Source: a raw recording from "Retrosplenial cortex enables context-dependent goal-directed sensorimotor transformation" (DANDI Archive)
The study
Thirsty head-fixed mice learn to lick for water within 1 s of a 3 ms deflection of one whisker, but only while one of two background noises plays (they alternate every 20 trials); licking after a tone is always rewarded. The authors ask how context changes the flow of cortical activity from sensation to movement.

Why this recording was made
It is one of many sessions, not chosen for what it shows. Awake female mouse RD054, left dorsal cortex through cleared skull, widefield. GCaMP6f in layer 2/3 excitatory neurons (line inferred): brighter means more population calcium; cells are unresolved. One dF/F panel, each pixel's 25th percentile subtracted, -1.1% (black) to +3.9% (white). Anterior right, lateral up, midline along the bottom; the top right corner is outside the brain. Pixels 27.8 µm. 200 frames, 0.15 s each (15 raw frames averaged), 0-29.85 s. Pink noise (whisker not rewarded): whisker deflections at 2.9 and 12.5 s, no-stimulus trials at 20.8 and 28.9 s; no lick response recorded in any. Other movements are not listed. No haemodynamic, motion or bleaching correction was applied here, so blood volume can alter brightness.

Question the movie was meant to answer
Does cortical fluorescence change around whisker deflections or no-stimulus trials in this context, and if so where and when, or at other times?

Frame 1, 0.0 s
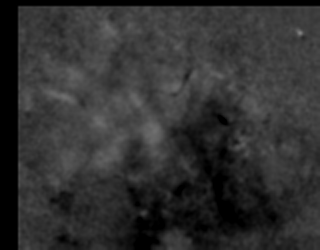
Layer 2/3 excitatory neurons across the left dorsal cortex are being read out as a population: spikes let calcium in, GCaMP6f brightens within tens of milliseconds and fades over a few hundred. In mice generally, a whisker deflection travels through brainstem and thalamus to the contralateral barrel cortex, then to secondary whisker somatosensory cortex and whisker motor cortex. When the animal licks, activity reaches frontal and tongue-jaw motor areas and spreads widely. Here the pink noise tells a trained mouse that the whisker is not worth a lick, so the test is how far a sensory response travels when no lick follows, against a background of spontaneous activity.

At the start, almost 3 s before the first deflection, the cortex is fairly quiet but not uniform. Medial cortex, from the middle of the field into frontal territory, sits below its own low baseline. Its neurons may be less active, but the low zone follows the midline and its large vessels, so blood volume or brain position is at least as likely a cause. Central and posterior cortex, probably including medial somatosensory and parietal areas, is slightly higher, with a weak local patch. The sharp, branching dark and bright strips follow vessels, so blood or slight brain motion probably contributes there too; one frame cannot separate these from neuronal calcium.

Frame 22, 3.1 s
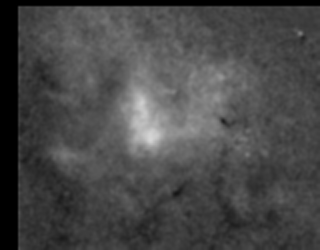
Within about 0.1 s of the first deflection, layer 2/3 neurons in a compact lateral-to-medial strip of central cortex switch from below baseline to strongly active, reaching their peak by 3.1 s. The strip gained almost 2% dF/F in one 0.15 s step. Timing, steepness and focus fit a whisker-evoked response. Its centre lies about 0.9 mm anteromedial to the approximate position of whisker somatosensory cortex, so it probably includes part of the barrel field but may reach limb or trunk cortex medially. A weaker arm extends anteriorly, perhaps early spread toward motor cortex, and a small posterior patch joins by 3.1 s; medial and frontal cortex stay moderate, so no cortex-wide activation appears.

This one trial is not proof, because spontaneous activity was already substantial. Much of the same region brightened broadly at 0.6 s with no stimulus, then faded by 1.1 s; activity next rose more medially (1.5 s) and in anterior cortex (2.1 s). Such shifting patches probably reflect network state or unlisted whisking or body movement, and a rebound from the pre-stimulus dip could add to the response. So focal and steep a rise favours calcium over blood volume, whose changes can also be sub-second but are usually broader.

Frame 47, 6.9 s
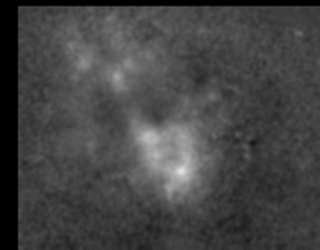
Layer 2/3 activity does not hold the post-deflection pattern. The central strip stays near its peak until about 3.5 s while broad posterior cortex joins in, then loses it by 3.8 s as medial and frontomedial cortex falls well below baseline. That decay fits a transient sensory volley, but spontaneous activity then takes over. The strongest burst comes at 4.6-4.8 s: central cortex and an anterior focus, lying between the expected tongue-jaw somatosensory and motor areas, fire together almost 2 s after the deflection. The anterolateral brain edge shifts in the same moment, so an orofacial or body movement is plausible, although no lick response was recorded.

A posterior medial band near the midline, probably over retrosplenial cortex, is active at 4.3 s, low at 5.7 s while central cortex is active, and high again at 6.3 s. These midline swings are no faster than those in a GFP mouse doing the same task, so blood volume or motion may produce them.

At 6.9 s a central-to-medial cluster is about as bright as the 3.1 s response. It probably covers limb or trunk somatosensory and adjacent motor cortex, perhaps driven by an unlisted movement. It overlaps the site where the earlier strip peaked medially, weakening the whisker assignment of that part; small foci near whisker somatosensory cortex are active with it.

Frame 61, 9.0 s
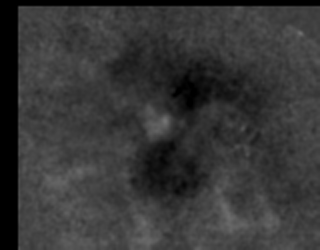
Layer 2/3 activity is still reorganising without a stimulus, and neighbouring cortical territories take turns. The central-to-medial cluster splits into two foci at 7.2 s, weakens by 7.7 s and is gone by 8.0 s. A more lateral central focus flashes at 8.1 s, probably in somatosensory cortex. Diffuse activity then occupies more lateral and posterior cortex, condensing by 8.7 s into a patch just lateral to the old cluster; posterolateral foci reappear briefly.

By 9.0 s the cluster's territory and an arc of anterolateral cortex lie well below baseline, while the shrinking patch between them sits where activity was low at 6.9 s. A shared drop in firing is one explanation, perhaps from a change in brain state or movement. Speed does not decide it, because regional dips of this size and rate also occur in a GFP mouse doing the same task, where only blood or movement can cause them. The medial dip, building from 8.2 s, follows the 6.9 s activation by more than a second, as delayed vasodilation would. Swings this large, in both directions, mean the second deflection must be judged against its immediate pre-stimulus state.

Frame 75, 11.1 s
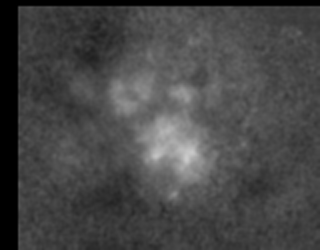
Layer 2/3 neurons in the central-to-medial territory go from suppressed to strongly active again, more than a second before the next deflection, so this site can be recruited without a delivered whisker stimulus. Its dip persists at 9.3 s and has lifted by 9.8 s. A dip beginning a little over 1 s after the 6.9 s activation and lasting about 1.5 s is compatible with delayed vasodilation; negative signals about 1 s after visual stimulation also appear in mice with a calcium-insensitive fluorophore (PMC8285666).

By 10.1 s a population in or near the barrel field and a medial one are active together. They sharpen into separate foci at 10.4 s, as if distant somatosensory or sensorimotor areas shared an input, perhaps from unlisted whisking or limb movement. By 10.5-10.7 s posterior foci are strongest; at 10.8 s central and anterolateral cortex falls below baseline while bands near the midline are high. By 11.1 s this reverses, with the large central cluster joined by smaller lateral foci and midline cortex quiet. This repeats the earlier turn-taking and probably reflects alternating network states. The compact foci, changing in opposite directions side by side, favour calcium more than the speed does; brain motion may sharpen the vessel-like strips.

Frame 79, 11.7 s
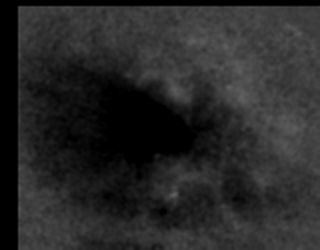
The central-to-medial population lets go of its activity within about 0.3 s: by 11.4 s only an anteromedial remnant is left, while lateral foci merge into a brief arc and posterior cortex brightens modestly. That sequence fits spontaneous activity passing between neighbouring territories as calcium clears. By 11.6 s the lateral foci fade too, and central cortex dips below baseline.

At 11.7 s the dip deepens and spreads posteriorly beyond the display's lower limit, while anterolateral cortex holds its level. A synchronous pause in firing, perhaps a down state, could contribute because the dip had already begun centrally. However, posterior cortex was not elevated at 11.6 s, so such a loss in 0.15 s is hard to explain by calcium decay alone. It is also too fast for ordinary vasodilation; a shadow, movement or change in illumination is possible. The next deflection is still 0.8 s away, so this drop is not whisker-evoked, but a rebound from it could mimic a response.

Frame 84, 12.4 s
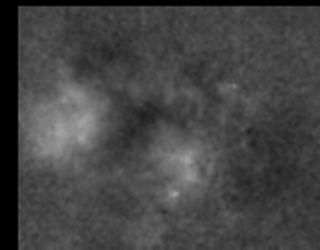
Layer 2/3 activity returns from the posterior side, as the deep central suppression retreats. The dip remains beyond the lower display limit at 11.8 s, contracts to a compact core by 12.2 s and is nearly gone by 12.4 s. This graded, regional recovery over about 0.6 s argues against a uniform illumination change, but it does not identify a pause in firing: a GFP mouse doing the same task shows a deep central lull that also clears regionally, over about a second. A local fall in firing, blood volume and brain motion all remain possible.

Posterior cortex, probably visual, rises above its level by 12.0 s and gathers into a strong patch by 12.3 s, while midline activity appears briefly and fades. The patch precedes the deflection, so it is spontaneous or tied to an unlisted movement.

The central-to-medial cluster returns only at 12.4 s. A rebound is plausible, since this site has been recruited without a stimulus, but this averaged frame may include the first moments after the 12.5 s deflection. It lies medial to the strip that rose after the first deflection, and that strip's own site is still slightly below baseline.

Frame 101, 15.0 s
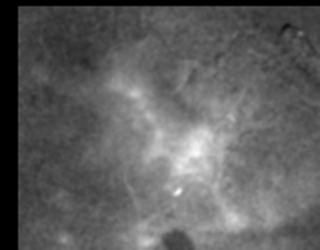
Layer 2/3 neurons at the centre of the earlier strip rise steeply again within about 0.1-0.2 s of the second deflection. Between 12.4 and 12.6 s this compact site gains almost 1.9% dF/F, nearly the same step as after the first deflection and within about 0.25 mm of it, and a lateral column of cortex and the medial cluster brighten too. Recovery from the pre-stimulus lull had begun and probably adds to it, but the rise is sharpest at this one site. That repetition strengthens the whisker reading. The response is smaller and briefer than the first: it is already falling at 12.8 s and nearly gone by 12.9 s, leaving a medial focus and weak lateral foci, with no frontal spread. By 13.3 s central cortex is low while anterolateral and midline cortex is modestly active, and activity stays low through 14.1 s.

From about 14.3 s a broad ring of central and lateral cortex, probably somatosensory, lights up. By 15.0 s activity concentrates in the central-to-medial cluster with a lateral arm, and frontomedial cortex also rises. An unlisted whisker, limb or body movement is likely: vessel outlines and the anterolateral brain edge sharpen together, indicating brain motion that may add to the signal. The layout overlaps the earlier strip, so position alone does not identify a whisker response.

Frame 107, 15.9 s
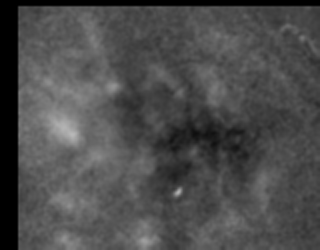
Layer 2/3 neurons across a connected chain of areas, probably somatosensory and adjacent motor cortex, fire together and then fall nearly silent. At 15.2 s a posterolateral focus, possibly in or near the barrel field, and a medial focus join in a V whose other arm runs anterolaterally, with a weaker frontomedial band. The peaks exceed the display limit through 15.5 s, as the medial end of the V fills in anteriorly, while midline posterior cortex stays low. The layout could follow the body map from whiskers through trunk and limbs, so a whole-body movement is plausible. Starting about 2 s after the deflection, this is unlikely to be a direct whisker response.

Brain motion explains less than I suggested at 15.0 s: vessel outlines give way to smooth, regional signal, and the anterolateral edge stays displaced after activity collapses.

The anterior arm fails first at 15.6 s; the posterior arm lingers until 15.8 s. By 15.9 s central cortex is below baseline, probably from reduced firing, perhaps with early vasodilation, while a posterior, probably visual, patch rises.

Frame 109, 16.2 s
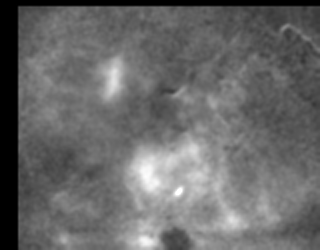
Layer 2/3 populations swing from a deep regional lull to strong activity in about 0.15 s, with no stimulus for the past 3.7 s. At 16.1 s the central suppression is still deepening and extending posterolaterally, while midline foci strengthen and the posterior, probably visual, patch grows diffuse. By 16.2 s most of the suppressed area is back near its own low baseline. The central-to-medial cluster, just medial to the deepest part of the dip, is strongly active, most of all at its posterior edge, and a separate elongated posterolateral focus joins it, near the expected border of primary and secondary whisker somatosensory cortex. These are close to the ends of the posterior arm of the V at 15.2 s, so the same pair of areas has been recruited twice in a second. A shared input, perhaps from an unlisted movement, is plausible, as is rebound from synchronous silence.

So fast a recovery weakens the vasodilation I suggested at 15.9 s. The anterolateral edge and a dark midline spot sharpen too, so brain motion may contribute locally, but hardly explains the smooth regional rise.

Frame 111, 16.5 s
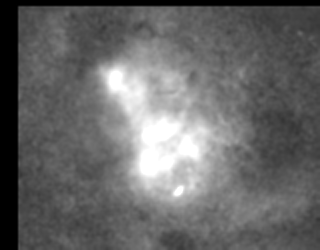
Layer 2/3 neurons in the central-to-medial territory and the posterolateral focus fire harder together, then become linked as activity shifts laterally. By 16.4 s both exceed the display limit, with only a faint bridge between them, and the signal averaged over the whole field is higher than at any earlier moment. By 16.5 s the medial part of the cluster has weakened and the rest has resolved into several foci, while its lateral edge and the bridge strengthen. Cortex near the deepest part of the 16.1 s dip is thus recruited last, which fits recovery from suppression or sequential sensorimotor input, perhaps from trunk or limb toward whisker areas.

The chain recalls the posterior arm of the 15.2 s V. Anterolateral cortex near the tongue-jaw areas rises almost as far as it did then, but spread more diffusely, while midline and frontomedial foci fade. The event is therefore widespread with a sensorimotor peak, so arousal or a body movement could drive it; about 4 s after the deflection, it is not a direct whisker response. The anterolateral edge vanishes by 16.5 s while activity remains strong, so brain displacement cannot explain it.

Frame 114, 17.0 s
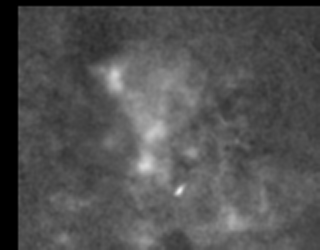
Layer 2/3 neurons reach a brief, wider peak and then release the whole sensorimotor chain together. At 16.6 s the central foci merge, the anterior focus strengthens, and weaker activity spreads into lateral and frontomedial cortex. This outward spread weakens the medial-to-lateral sequence I suggested at 16.5 s; recurrent excitation between neighbouring areas, or shared input from an unlisted movement, fits as well. Anterolateral cortex rises too, while posterior, probably visual, cortex stays modest and falls, so recruitment is broad but centred on sensorimotor areas.

By 16.8 s the activity has dropped sharply, leaving foci at the posterolateral, central and anterior sites, and by 17.0 s these are fainter but still in place. Such fading on the spot suggests firing has fallen and calcium is clearing, rather than activity travelling onward. Unlike at 15.9 s, no deep central suppression follows yet. A modest frontomedial patch near the midline stands out as the rest fades. The tiny spot that stays sharp throughout is probably not neuronal calcium.

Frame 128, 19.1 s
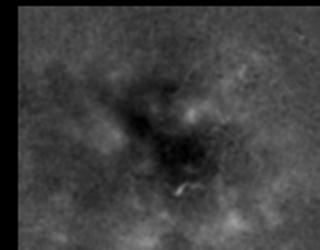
Layer 2/3 neurons in the sensorimotor chain re-engage, peak and then fall silent, nearly 6 s after the last deflection. Central and posterolateral foci persist through 17.7 s amid suppressed surroundings, longer than GCaMP6f decay alone should allow, so firing probably continued rather than ending as I suggested at 17.0 s.

The chain strengthens by 18.0 s, and at 18.3 s activity floods central and anterior cortex as the posterolateral focus weakens and midline cortex dips. By 18.8 s it has contracted to an anterior-reaching arm, with the medial centre already falling.

At 19.1 s a deep dip covers much of the former chain, while posterior and midline populations are modestly active. This resembles the 15.9 s collapse, except that the anterior arm now outlasts the rest. Recurrent excitation followed by inhibition or reduced drive could explain the cycle, as could an unlisted movement. The persistent sharp spot lengthens into a vessel-like curve, supporting a non-neuronal origin.

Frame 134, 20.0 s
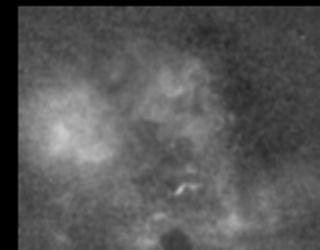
Layer 2/3 signal in central cortex sinks into the largest lull since the one at 11.7 s, then recovers in a regional sequence with no stimulus. The dip consolidates from the former chain into a broad core beyond the lower display limit, widest at 19.5 s, while a small lateral focus lights up at its edge. By 19.6 s only a remnant remains, and midline and frontomedial cortex flashes briefly. Silence ending in renewed firing would fit, and the lull does follow strong activity, but that is also when vasodilation would be expected, and a GFP mouse doing the same task shows changes nearly as fast. Vessel-like lines during the flash suggest that brain motion contributes there.

At 20.0 s a broad posterior population, probably visual, becomes strongly active, with weaker lateral-central activity, while anterolateral cortex quiets. Its local, smooth profile favours calcium. Posterior activation also accompanied the recovery around 12 s, so this may be a recurring network pattern. An unlisted movement could still drive it, but the no-stimulus trial cannot, being 0.8 s away.

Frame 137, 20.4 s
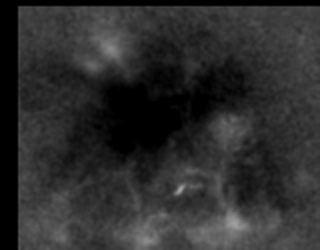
Layer 2/3 signal falls back into a deep central lull about 0.9 s after the last one, so the recovery at 20.0 s was brief. Posterior, probably visual, activity holds and broadens at 20.1 s while central activity fades. By 20.3 s the posterior population has mostly quieted and patchy dips open centrally. At 20.4 s these merge into a core beyond the lower display limit, about 3 mm² in area, with an anterolateral extension.

A shared pause in firing is possible, because paired posterolateral foci strengthen just as the core deepens and a central-anterior focus, near tongue-jaw motor cortex, survives. A uniform illumination change would not spare or raise these sites, though blood volume can fall and rise regionally too. The posterolateral pair lies lateral to the barrel field, probably toward secondary somatosensory or auditory cortex. Still, the last 0.15 s drop is steep for calcium clearance alone, and the dark midline spot fades with it, so brain motion may contribute.

The lull covers much the same territory as at 19.5 s, but the active edge has moved: the focus then lay about 1.5 mm farther anterior. It precedes the 20.8 s no-stimulus trial, so any rise there could be a rebound.

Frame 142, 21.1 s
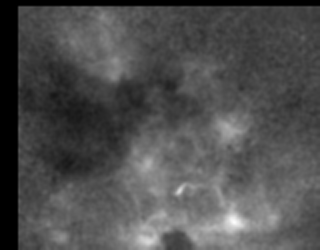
Layer 2/3 neurons leave the central lull in stages, and the 20.8 s no-stimulus trial produces no abrupt activation, either widespread or at the site that rose after both deflections. Recovery starts before it: by 20.6 s the suppressed core has shrunk and posterior medial cortex, probably retrosplenial, has risen, but the lull partly returns at 20.7 s. This stuttering suggests uneven local recovery, without one synchronous rebound. The midline spot stays dark through the relapse, so brain motion is a poor explanation for that second dip.

The dip contracts through 21.0 s, and by 21.1 s, about 0.3 s after trial onset, a medial part of the central territory is moderately active while the low zone lies more posteriorly. The strip that rose within 0.1 s of each deflection was still below baseline at 21.0 s and is only just above it now, a gradual climb without the earlier step. Posterolateral activity widens toward auditory cortex, and the surviving central-anterior focus, near tongue-jaw motor cortex, strengthens. The bright midline foci accompany sharp vessel outlines, so blood volume or motion probably contributes there.

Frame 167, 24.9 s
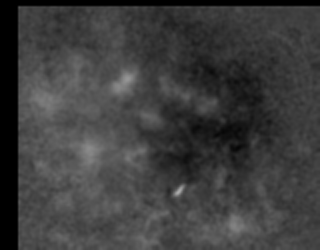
Layer 2/3 neurons in the sensorimotor chain rebuild activity, release it, and end in a new lull displaced anteriorly, all without a whisker stimulus. By 21.8 s the posterior suppression has lifted and central cortex is broadly active. After patchy central dips around 22.0 s, the central-to-medial cluster and a posterolateral focus are strong and linked at 22.2-22.4 s. Coming about 1.5 s after the no-stimulus trial began, this suggests spontaneous recruitment or an unlisted movement, and shows again that a linked central and posterolateral layout does not require whisker input.

By 22.9 s central cortex is low, and by 23.1 s there is only a weak medial band and diffuse posterior signal. Central neurons then re-ignite: two joined lobes are clearly active at 23.4 s. By 23.7 s an arc of suppression surrounds what remains of them. A posterolateral focus flares at 24.0 s, central cortex partly recovers at 24.3 s, and by 24.9 s a lull covers central-anterior cortex, probably including motor areas, while posterior and posterolateral foci remain modestly active. This regional pattern argues against uniform dimming, though blood volume remains possible.

The midline foci peak at 21.8-22.1 s with sharp vessels and the dark spot, then fade with them by 22.4 s, strengthening the case for motion or blood volume there.

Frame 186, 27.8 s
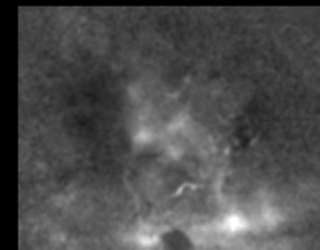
Layer 2/3 activity trades places along the posterior-anterior axis, with no stimulus before the 28.9 s trial. The anterior lull first deepens and spreads through central cortex, passing the lower display limit over about 3 mm² at 25.2 s, one of the largest lulls so far. It shrinks to a central remnant by 25.4 s, and posterior, probably visual, populations become strongly active at 25.8 s. They ease by 26.2-26.4 s while central cortex sinks to the display floor again, then peak higher at 26.6-26.7 s and fade by 27.3 s. Two separate surges mean that firing was renewed rather than decaying once. Posterior recruitment is therefore not simply part of central recovery, as I implied at 20.0 s.

At 27.3 s a central focus is strong. By 27.8 s several linked foci extend posteriorly, while the former posterior patch is below baseline. Competing network states or an unlisted movement could drive this exchange, and blood volume may deepen the lulls.

From 26.4 s the midline foci, vessel outlines and dark spot persist nearly unchanged while cortex reverses, so sustained brain displacement or blood volume probably dominates there.

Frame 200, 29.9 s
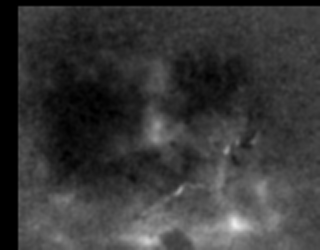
Layer 2/3 neurons carry their turn-taking through the second no-stimulus trial, ending in a split lull. By 28.5 s the central-to-medial territory fills while a linked focus and weaker posterolateral sites are active; by 28.8 s the medial part has quieted, leaving the focus. At 29.1 s, 0.2 s after trial onset, activity is only patchy and moderate, weaker than at the same delay after the first deflection. A V-shaped chain, resembling the one at 15.2 s, appears at 29.3 s and the central population peaks at 29.4 s, half a second after trial onset, then shrinks through 29.6 s to an island by 29.9 s, between deep posterior and anterolateral dips. Local drive or recurrent excitation may sustain it as its neighbours fall; an unlisted movement remains possible.

Midline foci fade by 29.4 s and partly return by 29.9 s while the curved vessel stays sharp, so displacement alone explains them less well than I suggested.

Overall, both deflections were followed within about 0.2 s by an equally abrupt local rise at one central site, and neither no-stimulus trial was. That makes a whisker response likely there, although two trials amid similar unprompted activity fall short of proof.

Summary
Layer 2/3 excitatory neurons in the left dorsal cortex alternated between regional activation and lulls throughout the movie, mostly without a stimulus. GCaMP6f reports their pooled calcium; compact, steep rises are probably firing, but broad swings and lulls may include blood volume or motion, since a GFP mouse in the same task shows swings of similar size and deep central lulls. After the first deflection, a central strip, probably somatosensory, rose within 0.1 s, held its peak until about 3.5 s and lost it by 3.8 s. After the second, the same site rose as abruptly at 12.6 s from a lull, but to a lower peak, and was nearly back by 12.9 s. A probable sensorimotor chain activated strongly at 15.0-15.5, 16.2-16.6 and 18.0-18.3 s, more than 2 s after a deflection; a central and tongue-jaw-area burst came at 4.6 s. Activations at 15.5 and 18.3 s gave way to central lulls by 15.9 and 19.1 s. Lulls passed the lower display limit around 11.7, 19.5, 20.4, 25.2 and 26.3 s. Posterior, probably visual, cortex rose around 12.3, 20.0, 25.8 and 26.6 s. Recurrent excitation, inhibition, changing drive or unlisted movement could produce this turn-taking. The movie ended with a central island active between two dips.

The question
Yes, probably, in a small region and briefly. After both deflections a compact central site, about 0.9 mm anteromedial to the approximate barrel-field position, gained about 1.9% dF/F in one 0.15 s step, at 3.0 and 12.6 s. These were its two largest local steps in the movie, and the two sites lay within about 0.25 mm. The first response had a weak anterior arm, the second none clearly, and neither spread across frontal cortex. The no-stimulus trials brought no such step: activity rose gradually after 20.8 s, and a strong central population peaked at 29.4 s, half a second after onset. The strongest activity and deepest lulls came at other times (11.7, 15.2-16.6, 18.3, 19.5, 20.4, 25.2 s). Recovery from a pre-stimulus dip preceded both responses, and only two deflections, unlisted movement and uncorrected blood volume limit confidence. Without rewarded trials the effect of context is untested.

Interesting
1. Deep central lulls returned to much the same territory (11.7, 19.5, 20.4, 25.2 s) while other foci stayed active beside them. They could be local down states in an awake animal, or blood absorbing light; a GFP mouse shows a comparable lull, though it took about 0.6 s to build and over a second to clear, slower than most here. Low to moderate confidence that they are neuronal; low that they are down states. Test: local field potential and unit recording there, with haemodynamic correction and pupil tracking.

2. Central-to-medial cortex and a focus near the border of primary and secondary whisker cortex activated together without a whisker stimulus (15.2, 16.4 and 18.0 s, at closely matching sites); looser pairs at 10.4 and 22.4 s used sites up to about 1 mm away. A shared thalamic or motor input, or direct cortical coupling, could join them. Moderate to high confidence in the pairing at matching sites, low in its cause. Test: map both sites by touching whiskers and limbs, film the body, and silence one site while imaging the other.

3. Posterior, probably visual, cortex surged twice while central cortex stayed low (25.8 and 26.6 s), suggesting competing networks or a shift in arousal. Low to moderate confidence, because posterior rises also accompanied central recovery. Test: lagged correlations over many sessions, with movement and pupil regressed out.

